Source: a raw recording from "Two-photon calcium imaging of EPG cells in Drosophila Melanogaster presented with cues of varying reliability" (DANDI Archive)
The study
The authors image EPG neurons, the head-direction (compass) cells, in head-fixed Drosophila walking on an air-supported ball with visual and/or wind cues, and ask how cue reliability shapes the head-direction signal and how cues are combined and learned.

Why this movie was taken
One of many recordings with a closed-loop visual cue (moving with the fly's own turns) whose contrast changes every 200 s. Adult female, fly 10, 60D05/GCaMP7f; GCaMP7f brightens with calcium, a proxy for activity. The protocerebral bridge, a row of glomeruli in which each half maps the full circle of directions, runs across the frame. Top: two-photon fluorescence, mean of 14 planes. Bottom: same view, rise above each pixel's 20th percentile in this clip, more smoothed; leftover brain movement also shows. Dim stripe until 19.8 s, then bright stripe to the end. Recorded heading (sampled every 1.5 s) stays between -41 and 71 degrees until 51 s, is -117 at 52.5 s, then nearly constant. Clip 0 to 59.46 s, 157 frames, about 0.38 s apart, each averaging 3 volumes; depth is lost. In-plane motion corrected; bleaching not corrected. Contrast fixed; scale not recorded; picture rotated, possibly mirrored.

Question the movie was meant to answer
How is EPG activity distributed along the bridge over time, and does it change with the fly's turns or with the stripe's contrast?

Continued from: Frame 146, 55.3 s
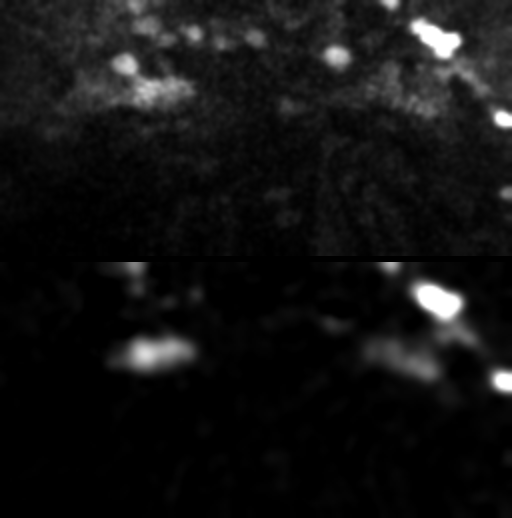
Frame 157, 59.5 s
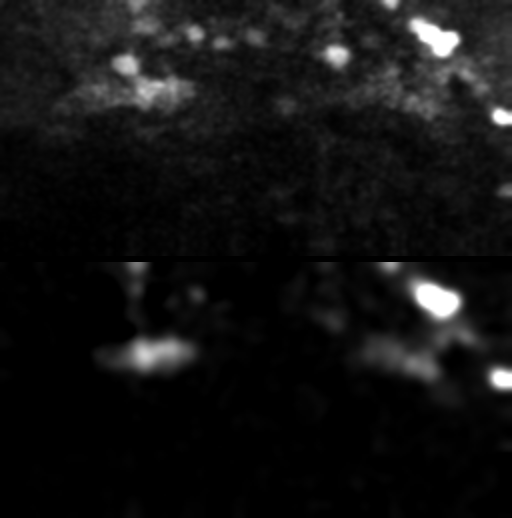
The EPG bump now holds one heading instead of moving on. In the stronger half, the same two neighbouring middle glomeruli stay active for four seconds, the outer one clearly ahead. The other half keeps its paired zone, whose two parts trade small differences little larger than frame-to-frame flicker. The creep I described at 55.3 s therefore does not continue, and may have been only settling or fluctuation.

GCaMP7f signal from one burst should largely decay over this time, so these neurons are probably still firing. With recorded heading nearly constant, recurrent excitation, perhaps anchored by the bright stripe, could sustain them while inhibition silences the rest. The bump stays about as strong as under the dim stripe at the start, and the partner zone is stronger than most of what came before, although the fly is not turning. Turning is therefore not needed to keep it strong here; whether the fly is walking straight or standing is not recorded. A faint flank flares outward at about 57.6 s in both halves and mostly subsides by 59.5 s, possibly weak recruitment of neighbours, but the peak does not follow it.

The saturated soma pair and nearby process remain bright, consistent with continued activity. The stripe has not changed, so this stability cannot be credited to contrast alone.

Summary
EPG neurons encode heading as a bump of activity, held in other work by local excitation and broad inhibition, pushed by turning signals and anchored by vision. Here the bump appears as paired GCaMP7f zones, one per bridge half, which mostly shift the same way together.

From 0 to 21.3 s the bump swung to and fro among the outer glomeruli of the stronger half, with a partner in inner-to-middle glomeruli of the other. Between 21.7 and 25.2 s it moved to the inner glomeruli, by a route the movie does not resolve. It returned outward across the map's seam, where outer and inner ends represent nearby directions, at 32.4 to 36.6 s, crossed back at 38.5 to 40.4 s, nearly vanished until 43.5 s and reignited at 44.2 s. A blurred handover at 49.2 s took it to the inner neurons. From 51.5 to 53.0 s it swept from the outer end to the middle glomeruli. Apart from slight creep, it stayed there to 59.5 s.

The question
The distribution is clear: usually one localized zone per half, moving in step (0 to 6.9, 21.7 to 22.5 and 51.8 to 53.0 s). The link to turns is good but not constant. Under the dim stripe bump position followed recorded heading (correlation about 0.8 over 15 samples), with falling heading taking it inward, although it moved only about half as far as the heading. Reversals at 32 to 36 s and the large sweep at 51.5 to 53.0 s, when heading fell by about 180 degrees, go the same way. From 24 to 32 s, however, the bump sat about 150 degrees from its earlier alignment with heading.

Contrast shows no immediate effect on position and no gain in amplitude at 19.8 s. The realignment follows about two seconds later, so the bright stripe could have caused it, but one switch cannot show this. In recordings of two other flies through the same switch, the alignment stayed steady across it and activity did not fall consistently.

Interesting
1. The bump's alignment with heading shifted at about 22 s and then wandered until the late sweep. It may have been re-anchored by the brighter stripe, or slipped while weak; in other work the bump can shift relative to heading (PMC5440168). The shift is clear, the cause uncertain, because stripe position is not given. Repeated switches in one fly, with stripe position logged, would test it.

2. Bump amplitude fell after about 22 s, even in the same outer glomeruli on later visits, nearly vanished until 43.5 s, then recovered within two frames under the same bright stripe. Recorded turning does not explain this simply: the bump was strong at the end, when heading was constant. Walking speed or arousal may set the drive, and depth shifts may contribute, especially at 49.2 to 50.3 s. Ball speed could be compared with amplitude, using a calcium-insensitive second fluorophore to control for movement.

3. Some somata follow particular glomeruli and outlast them: the pair above the outer glomeruli dimmed late after 38.5 s, the far-lateral soma rose with the inner group, and the pair lateral to the weaker half followed its middle glomeruli. Slow somatic calcium clearance could explain the lag, which was often under a second. My confidence is moderate for these pairings and low for the soma near the midline. Single-cell photoactivation and faster volumetric imaging would test both.

